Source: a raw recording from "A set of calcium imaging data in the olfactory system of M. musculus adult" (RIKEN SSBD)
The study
In vivo two-photon GCaMP imaging in living adult mice, from sensory neurons in the nose to mitral/tufted cells in the olfactory bulb, comparing activity during nasal airflow (natural breathing, artificial sniffs or continuous flow) and during odors at several dilutions.

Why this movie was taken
It is one of a series pairing two amyl acetate/valeraldehyde mixtures with periodic or continuous airflow. Here: mixture 'AAval' 1:100000 (proportions unknown), continuous airflow; the odor itself may be pulsed. Signal is from mitral/tufted cells, inferred to be dendrites in glomeruli; GCaMP variant not recorded. Both panels show the same 509 x 24 µm strip. Top: fluorescence (gray, brighter when calcium rises). Bottom: dF/F against the mean of 41-46 s, blurred 4 µm: black no change, red +30%, yellow +80%, white +150% or more, blue -25%, cyan -50%. 188 frames, 0.106 s apart, each the mean of 3 scans, cover 41.0-60.8 s of a 315 s recording. Stimulus times are not recorded; the first of six presentations is inferred to start at about 48 s, from other sampled trials. No motion or bleaching correction; the strip is narrow. The recording was not chosen for its content and may be uneventful.

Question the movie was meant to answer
Does mitral/tufted calcium signal change around the odor presentation under continuous airflow, and if so where along the strip and when?

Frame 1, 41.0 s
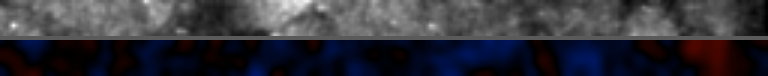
Mitral and tufted cells, the output neurons of the olfactory bulb, appear to be resting here, with only weak, patchy calcium fluctuations before the inferred odor onset near 48 s. Each cell typically sends its primary dendrite into one glomerulus, where its tuft receives glutamate from sensory axons sharing one odorant receptor. Depolarization and spiking let calcium into the tuft and brighten GCaMP, while periglomerular and granule cell inhibition can hold the signal down. The mottled bright neuropil fits dendritic tufts packed in neighbouring glomeruli; the darker gaps are probably vessels or unlabelled cells and axons between them.

In other work, nasal airflow alone, patterned or steady, excites sensory axons in about half of all glomeruli (reviewed in PMC13116878), and sniffing paces bulb activity. Continuous flow removes much of that rhythm, so the experiment asks whether a dilute amyl acetate/valeraldehyde mixture still excites or suppresses particular glomeruli against steady input.

Most of the strip now lies near or slightly below its 41-46 s mean, including the enlarged region, while one patch near an end is slightly higher, by no more than about 10%. That patch could be spontaneous activity or airflow-driven input, but slight tissue movement or noise could also produce it, and one frame cannot separate these.

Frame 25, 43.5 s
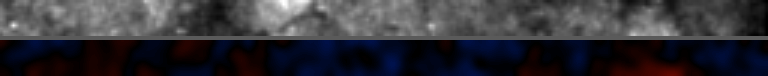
The mitral and tufted cells fluctuate weakly together before the inferred odor onset, then return to rest. Around 42.3 s calcium rises slightly, mostly by 5-15%, across several neighbouring patches of neuropil. By 42.7 s it remains raised, by about 10%, mainly in one mid-strip patch about 70 µm wide, close to the median glomerular diameter of about 78 µm in young adult mice (PMC12686850), and by 43.1 s this has faded. Now that neuropil is again at or slightly below its mean.

Tufts sharing a glomerulus receive common sensory input and excite one another, so weak synchronous spiking within one glomerulus could produce the confined later phase. The broader start suggests a shared drive, perhaps airflow input or spontaneous network activity, although a rise this small is only about twice the ongoing fluctuation. Landmarks stay in place, arguing against a large sideways shift, but a small depth movement could mimic the rise.

The raised patch near one end at 41.0 s was gone by 41.4 s and came and went afterwards, so it was not sustained activity.

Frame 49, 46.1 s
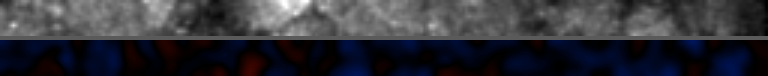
Mitral and tufted cells still show no sustained response before the inferred odor onset. Calcium instead rises briefly in different patches of neuropil at different times, never by more than about 20%. The small bright patch raised by 10-15% around 43.6 s is back at its mean by 43.9 s. The end patch beyond it rises by about 15% at 44.1 s and fades within 0.3 s. On its other side, a patch about 55 µm wide rises by about 12% at 44.4 s, falls, and rises again at 45.7 s. At 45.2 s a stretch of roughly 120 µm across the dark gap from the brightest neuropil rises, most strongly in a wedge at the gap's margin, which reaches about 20% and is back near its mean by 45.7 s.

Because the patches peak separately, one drive shared by the whole strip is unlikely. Spontaneous or airflow-driven spiking within separate groups of tufts would fit, with the recurrence at 45.7 s probably marking one glomerulus. Most rises are too brief and small to exclude noise or small depth movements. By 46.1 s the strip is near baseline, which sets the level any odor response must exceed.

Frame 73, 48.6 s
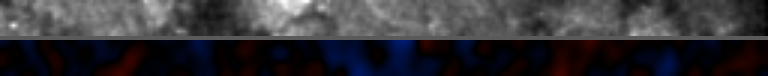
Mitral and tufted cells still show no sustained odor response by 48.6 s, about half a second past the inferred onset. Either the odor has not yet reached the nose, or this dilution barely drives the glomeruli sampled here; since the onset time is itself inferred, the frames cannot tell these apart.

Calcium keeps fluctuating in separate patches. Mid-strip neuropil about 70 µm wide dips by about 7% around 46.5 s and recovers by 46.9 s. A stretch of roughly 160 µm beyond it rises weakly at 47.4 s, mostly fading by 47.8 s. Recovery this fast makes inhibition of tuft firing hard to distinguish from noise or a small depth movement.

The end patch beyond the small bright patch rises by about 15% around 48.2 s and is back near its mean by 48.6 s, and the 55 µm patch on the other side of the small bright patch flickers to a similar height at 48.5 s. Brief bursts in a few tufts could produce both. The end patch made an equally large rise at 44.1 s, well before any odor, so its timing near the inferred onset may be coincidence; a lasting odor drive should hold it up or bring it back.

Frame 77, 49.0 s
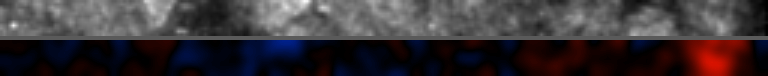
A group of mitral and tufted cell tufts has probably just fired together, about a second after the inferred odor onset. Calcium there stays close to its mean through 48.9 s, then within about 0.1 s rises to nearly 30% in a patch about 30 µm wide at half height near the end of the strip, beyond the small bright neuropil patch. That is narrow for a glomerulus, so these tufts may belong to a small glomerulus or to the part of one that the thin strip crosses. A rise this abrupt and confined fits a synchronous burst driven by shared sensory input and tuft-to-tuft excitation, with GCaMP loading as calcium enters through voltage-gated channels.

The patch lies at the site of the brief 44.1 and 48.2 s rises, but it is already almost twice as high as either, so a repeat of that spontaneous flicker is a weaker explanation. Neighbouring landmarks stay put, arguing against sideways movement, although a local depth shift remains possible.

Elsewhere calcium changes weakly, including a dip in the brightest neuropil too brief to call inhibition. One raised frame cannot yet distinguish odor drive from a spontaneous burst.

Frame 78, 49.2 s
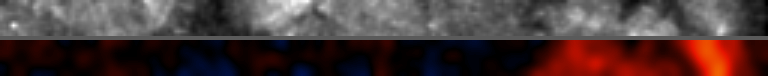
Mitral and tufted cells are now probably answering the odor in more than one glomerulus. In the end patch that rose first, calcium climbs further, from about 30% to roughly 50% in a slanting core, so these tufts are still being driven rather than decaying after a single burst. The neighbouring neuropil, about 100 µm long and only faintly raised at 49.0 s, reaches roughly 20-30% within 0.2 s and brightens in the raw fluorescence too.

The lag and the weaker band between them suggest separate glomeruli recruited in sequence, probably because their receptors differ in sensitivity to the mixture. Spread through lateral excitation is possible but less direct.

This rise is larger and broader than any earlier fluctuation, so an isolated spontaneous burst at 49.0 s now looks less likely. The rest of the strip stays near its mean, which argues against a strip-wide depth shift, though not a local one. Without recorded stimulus times, the link to odor remains inferred.

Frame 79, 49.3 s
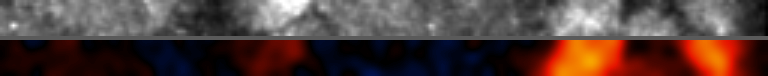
The tufts in the second responding glomerulus have now fired strongly together. Calcium there more than doubles in about 0.1 s, from 20-25% to about 60% at its core, overtaking the end patch that led the response. The rise concentrates in a block about 45 µm wide with fairly sharp sides, and the raw fluorescence brightens with it. The neuropil between the two patches does not follow and stays at a weak rise, so the 100 µm territory I described at 49.2 s was probably too broad for one glomerulus.

In other work, sensory glutamate, external tufted cell bursts and coupling between sister tufts make a glomerulus fire almost as a unit, which would explain so steep a rise. The end patch still edges up, to about 55%, so its tufts are probably still driven, although slow GCaMP decay would also help keep it bright. The weak gap argues against excitation simply spreading between them. The brightest neuropil also rises weakly, but no more than in its earlier fluctuations.

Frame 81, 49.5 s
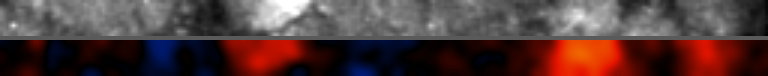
Mitral and tufted tufts in a third territory, the brightest neuropil, now appear to join the response, while the two glomeruli that fired first are already quieting. In the bright neuropil, calcium climbs over successive frames from roughly 15% to about 25% across some 45 µm. This steady build-up is more than twice its earlier weak flickers, so a later, slower response is more likely than I suggested at 49.3 s. Its half-rise comes about 0.2 s after that of the end patch. Its receptors may be less sensitive to the mixture, or its tufts may be slower to reach burst threshold.

The end patch, first to rise, drops from its 49.3 s peak of about 55% to just under 30%. The second glomerulus peaks about 0.1 s later, slightly above 60% at 49.4 s, then falls to just under 50%. Firing has probably eased in that same order, through burst termination, periglomerular inhibition or fading input. Opposite changes along the strip argue against uniform depth movement, though tilt could contribute.

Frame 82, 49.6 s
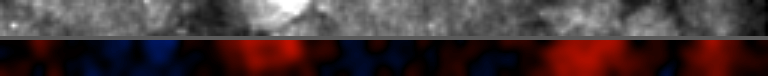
The tufts in all three responding territories now quiet together, before the response has become sustained. The second glomerulus changes most: calcium falls from just under 50% to roughly 20% in about 0.1 s, and its raw fluorescence dims too. The end patch eases from just under 30% to below 20%. The brightest neuropil slips only slightly, from about 25% to just above 20%, so its quieting is the least certain.

Synchronous bursts probably ended here, through periglomerular inhibition of tufts and sensory terminals or a lull in input. Losing over half the signal in one frame means that tuft firing stopped abruptly and that calcium clearance and GCaMP unbinding are quick here. Noise is several times smaller than this drop, and the neighbouring neuropil barely changes, which makes a depth shift an unlikely cause.

All three remain above their means, which fits residual calcium or weaker firing. The wedge of neuropil across the dark gap stays 5-10% low, too little to call inhibition.

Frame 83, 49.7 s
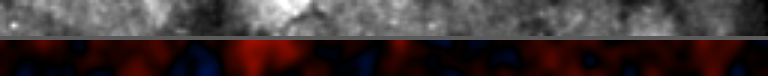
The tufts in the second glomerulus have now stopped firing together. Calcium there drops from about 20% to within 5-10% of the mean, with its core very slightly below. That is too small a dip to call inhibition. The whole transient, from steep rise to baseline, took about half a second, so this glomerulus probably gave a burst that feedback inhibition or a lull in input ended.

The other territories pause at the same time, but less completely. The end patch eases to about 10%. The brightest neuropil falls from about 25% at 49.5 s to just under 20%, its lowest level since 49.3 s, and so keeps more than half of its rise. Its tufts may still be weakly driven, or calcium may simply clear more slowly from them. A fall shared by territories of such different size and timing points to input or inhibition common to all three. Neuropil across the dark gap is back just above its mean, so its earlier dip was flicker.

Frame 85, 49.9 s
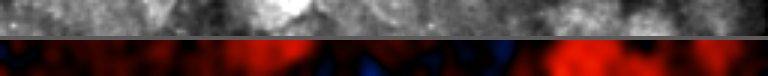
The tufts in the second glomerulus fire together again. Calcium there stays near its mean through 49.8 s, then reaches about 30% within 0.1 s across the same 45-50 µm territory, with matching brightening in raw fluorescence. The adjoining small bright patch rises to about 25% too, perhaps as part of this glomerulus or a neighbour. The glomerulus had therefore only paused.

The end patch recovers first, rising from about 10% at 49.7 s to just above 20% at 49.9 s, so it again precedes the second glomerulus, though this rise is small. Repetition in the same place about 0.6-0.7 s after the first steep rise fits continued sensory drive broken into bursts, perhaps by external tufted cell rhythms and periglomerular inhibition. Pulsing of the odor itself could also pace it, and two events do not establish a rhythm.

The brightest neuropil rebounds as well, from just under 20% to slightly above 25%. It thus shares the pause and the second rise, but never returns to its mean between them, so its course is shallower and slower rather than wholly separate.

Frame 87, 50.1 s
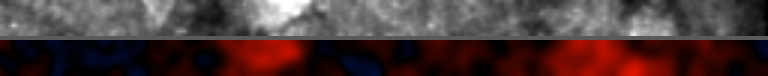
The tufts of the second glomerulus are finishing their repeat burst, which was weaker and shorter than the first. Calcium there climbs from just above 30% to nearly 40% at 50.0 s, then falls to roughly 20% within about 0.1 s, and its raw fluorescence dims. The end patch is already down to about 15% at 50.0 s, while the second glomerulus is still rising, and is close to its mean by 50.1 s. It has thus led both rise and fall twice, by about 0.1 s, as glomeruli with offset burst timing would. The smaller peak probably reflects adapting or fading sensory input, or stronger periglomerular inhibition.

The small bright patch between them keeps 25-30% as the second glomerulus falls, so it more likely holds tufts of a separate glomerulus. The brightest neuropil peaks a second time, near 27% at 50.0 s, and eases only to about 23%. Its slower fall supports weak drive outlasting the burst there and argues against a tissue shift common to the whole strip.

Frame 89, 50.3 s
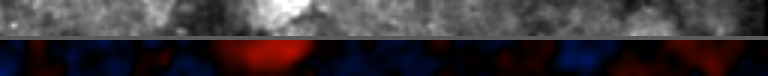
The tufts of the second glomerulus have gone quiet again, completing their second burst. Calcium there drops from about 15-20% to 5-10% at 50.2 s, then to roughly 10% below the mean at 50.3 s. The deeper dip than at 49.7 s could reflect periglomerular inhibition outlasting the burst, but neuropil elsewhere dips almost as far, so flicker explains it equally well.

The small bright patch follows, from about 25% to 15% and then near its mean. I took its persistence at 50.1 s as a sign of a separate glomerulus; a decline only 0.1-0.2 s later makes that less secure, since it may be a slower part of the same one.

The end patch rises slightly, to about 10-15%. It led both earlier bursts, so this may be the start of a third, though the rise is still within noise.

The brightest neuropil stays near 25% while its neighbours fall to baseline, strengthening the case for sustained, weak drive to its tufts under continuous airflow.

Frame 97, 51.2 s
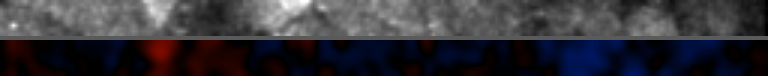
The tufts of the second glomerulus stay suppressed after their two bursts, while the brightest neuropil loses its drive. In the second glomerulus, calcium is about 9% below its mean at 50.4-50.5 s, reaching 15% low in its core, and remains 5-7% low to 51.2 s. No stretch of this length before the odor lay more than about 2% low, and the neighbouring neuropil stays much nearer its mean, so neither flicker, as I suggested at 50.3 s, nor a depth shift explains it well. Periglomerular inhibition or after-burst hyperpolarization may hold ongoing firing down. Sensory input may also have dropped: in other work, suppressed calcium in tufts nearly always came with reduced glutamate release onto them (PMC8059884).

The brightest neuropil drops from just above 20% to about 15% by 50.4 s, holds near or slightly above that until about 50.8 s, and is near its mean by 51.1 s. Its weak drive thus outlasted the bursts but was not maintained. The end patch fades too, so the third burst I considered did not develop.

Elsewhere, a spot about 15 µm wide near the far end, small enough for one cell or a few dendrites, flashes to nearly 30% at 50.5 s and fades within about 0.1 s. Across the dark gap, the wedge of neuropil about 20 µm wide reaches about 20% at 51.1 s. The same wedge rose before the odor at 45.2 s, so this is more likely spontaneous firing than a late response.

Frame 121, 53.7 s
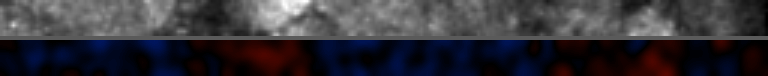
The mitral and tufted cells have left the burst phase for weak, intermittent activity, and no glomerulus repeats the steep firing of 49-50 s. In the second glomerulus, calcium mostly stays about 4-5% below its mean until 53.3 s, with brief returns near 51.7 s and 52.2 s, and is slightly above it by 53.7 s. The tufts therefore seem to be recovering slowly from mild suppression, probably by periglomerular inhibition, after-burst hyperpolarization or reduced sensory input, though values this small could also include slow drift in depth.

The clearest event is in the end patch, which rises to about 20% at 51.5 s and is back at its mean within about 0.2 s. It resembles the rises there at 44.1 and 48.2 s, before the response, so these tufts probably fire spontaneously from time to time.

The brightest neuropil rises only to about 10% at 52.4, 52.9 and 53.7 s. Flickers this size were common there before the odor, so they give no evidence of lingering odor drive. The wedge across the dark gap is below its mean by 51.7 s and rises again only briefly, to about 10%, around 52.4 s.

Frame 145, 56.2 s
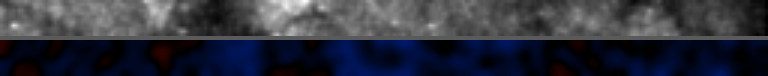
Mitral and tufted cells settle back to weak activity, with no burst like those at 49-50 s. The second glomerulus shows a modest rise: calcium there reaches about 10-15% across its 45-50 µm territory at 54.1-54.2 s, then falls to about 4% below its mean by 54.5 s. Because it fills the same territory, some tufts may have fired together briefly, but the glomerulus then wavers around or below its mean. My 53.7 s idea of steady recovery from suppression therefore looks too simple.

The wedge across the dark gap rises to nearly 20% at 54.7 s, as it did at 45.2 and 51.1 s. These repeats come seconds apart, before and after the response, which supports spontaneous firing in one group of tufts. The brightest neuropil loses its rise by 54.1 s and then stays at or below its mean, so lingering odor drive is unlikely there.

Mid-strip neuropil beyond it mostly stays about 3-8% low, and by 55.7-56.2 s weak dips extend along much of the strip. Reduced background firing or broad inhibition could cause this, but uncorrected bleaching or slow depth drift would explain so shallow and widespread a drop equally well.

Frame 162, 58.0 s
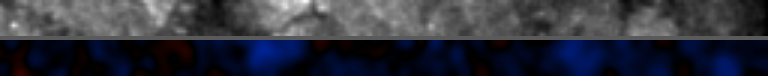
Mitral and tufted cells remain in weak, unsynchronized activity, and no glomerulus returns to the bursting of 49-50 s. The second glomerulus only wavers: calcium is about 4% above its mean at 57.1 s, patchy at 57.4 s, about 5% above at 57.5 s, and 5-6% below from 57.7 to 58.0 s. A few tufts may have fired together and then been inhibited, but a swing this small fits noise equally well.

The small spot near the far end that flashed at 50.5 s brightens again, to nearly 20%, at 57.2-57.4 s. It is small enough for one cell or a few dendrites, and probably fires on its own rather than with a glomerulus.

The brightest neuropil mostly stays slightly low and dips to about 7% below its mean, with up to 14% locally, at 58.0 s. One frame cannot establish inhibition, but the dip gives no support for lingering odor drive there.

Mid-strip neuropil, low until 57.0 s, is nearer its mean at 57.4 and 58.0 s. Bleaching does not reverse, so it cannot alone explain the widespread dip I described at 56.2 s; fluctuating background firing or small depth movements are more likely.

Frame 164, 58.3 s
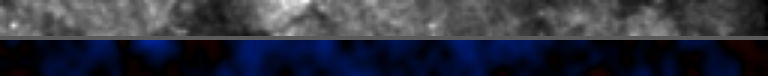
Mitral and tufted cells remain at weak background activity, with no burst or return of the odor-like response. Tufts of the second glomerulus recover from their dip: calcium about 10-15% below the mean at 58.0 s is close to it by 58.2 s and stays there at 58.3 s. Brief periglomerular inhibition could lift this fast, but a change so small and short also fits noise, so the rise-then-dip sequence I noted at 58.0 s is weak evidence for inhibition.

The brightest neuropil stays below its mean through all three frames, though less deeply than at 58.0 s, and mid-strip neuropil beside it slips to roughly 10% low by 58.3 s. Slightly reduced background firing is possible, as is a small depth shift. Because the second glomerulus recovers while mid-strip neuropil falls, neither uniform bleaching nor strip-wide inhibition explains the pattern well.

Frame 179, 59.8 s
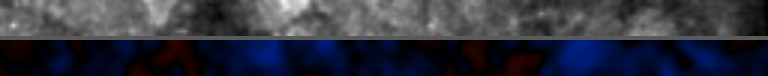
Mitral and tufted cells show no return of the odor-like bursting, only brief flickers and one steadier low. At 58.6 s the end patch rises to about 15% in a slanting stripe as the second glomerulus rises to about 10%. Both responded at 49 s, so a few tufts may have fired together, but the end patch made rises this large before the odor too, and it has mostly faded by 58.8 s. The second glomerulus rises alone to about 15% at 59.4 s, filling its territory, and is about 9% below its mean by 59.8 s. A small synchronous discharge followed by weaker firing would fit, though the fall is too recent to call inhibition.

The brightest neuropil stays about 5-9% below its mean for most of this interval, so its low at 58.0 s was not a one-frame dip. Reduced drive or inhibition is possible. The low is deepest beside the dark gap, but the tissue has shifted sideways by only a few tenths of a micrometre at most, too little to produce it. A slow loss of brightness, through bleaching or a small depth change, remains possible.

Mid-strip neuropil beside the second glomerulus rises about 10% at 59.6 s and is already patchy by 59.8 s, resembling earlier spontaneous fluctuations.

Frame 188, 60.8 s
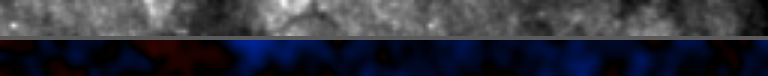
Mitral and tufted cells end the record in weak background activity, with no return of the bursts seen at 49-50 s. The second glomerulus changes most. Calcium there sits 7-10% below its mean until 60.2 s, with a core up to 17% low, is slightly above its mean at 60.3-60.4 s, and is again about 5% low by 60.7-60.8 s. Its tufts may have been released briefly from inhibition and fired weakly together, but a swing this small also fits noise.

The brightest neuropil stays low, by about 6% and briefly 9% at 60.7 s, while the opposite margin of the dark gap is raised by about 10%. The thin, dark, branching profile beside it, probably a capillary, keeps its place and its arched shape, and the tissue has shifted too little sideways to account for the low. Reduced background firing, slow bleaching or a small depth change are left, and the frames cannot choose between them.

Overall, the clearest response was confined to a few glomerulus-sized territories near 49-51 s. That timing fits odor drive, but without recorded stimulus times the link remains inferred.

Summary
Mitral and tufted cells send dendritic tufts into glomeruli. Sensory axons sharing one receptor excite each glomerulus, tuft-to-tuft coupling synchronizes firing, and local inhibition limits it.

From 41 to about 48.9 s, calcium only flickered in separate patches, by 20% or less. At 49.0 s an end patch about 30 µm wide rose, reaching about 55% at 49.3 s. A second territory, about 45 µm wide, jumped to slightly above 60% at 49.3-49.4 s. The brightest neuropil climbed to only about 25% by 49.5 s.

All three paused near 49.7 s, the second territory almost completely and the brightest neuropil only partly. The second territory rose again to nearly 40% at 50.0 s, then lay about 5-9% low from 50.4 to 51.2 s. The brightest neuropil peaked again near 27%, held above 20% until about 50.3 s and faded by 51.1 s. Afterwards the tufts returned to weak, intermittent activity. Adaptation, inhibition or fading input probably ended the response, but the movie does not show which.

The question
Yes for where and when; the odor link stays inferred. Calcium rises clearly about one second after the inferred onset, in two territories toward one end of the strip and more weakly in the brightest neuropil. The 49.0-49.6 s frames show sequential recruitment, and 49.9-50.1 s the repeat, while most mid-strip neuropil stays near its mean. By 53.7 s only weak rises remain, and 60.8 s shows none of the bursting.

Stimulus times are unrecorded and this is one presentation. However, three other recordings of the same strip, with either mixture and either airflow, show the same three territories rising between about 48.8 and 49.3 s in the same order, so spontaneous bursting is very unlikely. The brightest neuropil's rise recurs in all of them, though weakly in the other continuous-flow recording. Sideways movement is too small to explain any of these rises.

With periodic airflow, a mid-strip territory about 60 µm wide that does not respond to the odor oscillates at about 1.7 Hz throughout, matching the 0.6 s sniffs. Here it does not, as expected if continuous flow removed the sniff rhythm. One trial per condition cannot show how airflow changes the odor response itself.

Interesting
1. *Ordered recruitment.* The end patch led the second territory by about 0.1 s and the brightest neuropil by about 0.2 s; the other three recordings gave 0.10-0.15 s and 0.16-0.23 s. Receptor sensitivity or burst timing could differ. Good confidence in the order, little in the cause; compare all six presentations, several dilutions and each odorant alone, with faster imaging.

2. *Two bursts about 0.6 s apart despite continuous airflow.* The other continuous-flow recording repeats this interval, with the second territory again falling almost to baseline between bursts; with periodic airflow it stays raised by about 25-40%. Because the airflow-following territory shows no rhythm here, residual breathing is an unlikely pacemaker. External tufted cell rhythms and periglomerular inhibition could break steady drive into bursts, but odor pulsing could too. Moderate confidence in the two bursts, low in the cause. Record odor concentration and respiration, and block GABA receptors locally.

3. *A dip after bursting.* The second territory fell below its mean for about a second or more, and did so in all four recordings, which argues against depth drift. The brightest neuropil followed the same two peaks but declined slowly without such a dip. Inhibition may differ between glomeruli, or sensory input may drop: in other work, suppressed calcium in tufts nearly always came with reduced glutamate input (PMC8059884). Moderate confidence in the dip, low in the cause. Image glutamate at the tufts, sensory terminals and periglomerular cells in the same glomeruli.

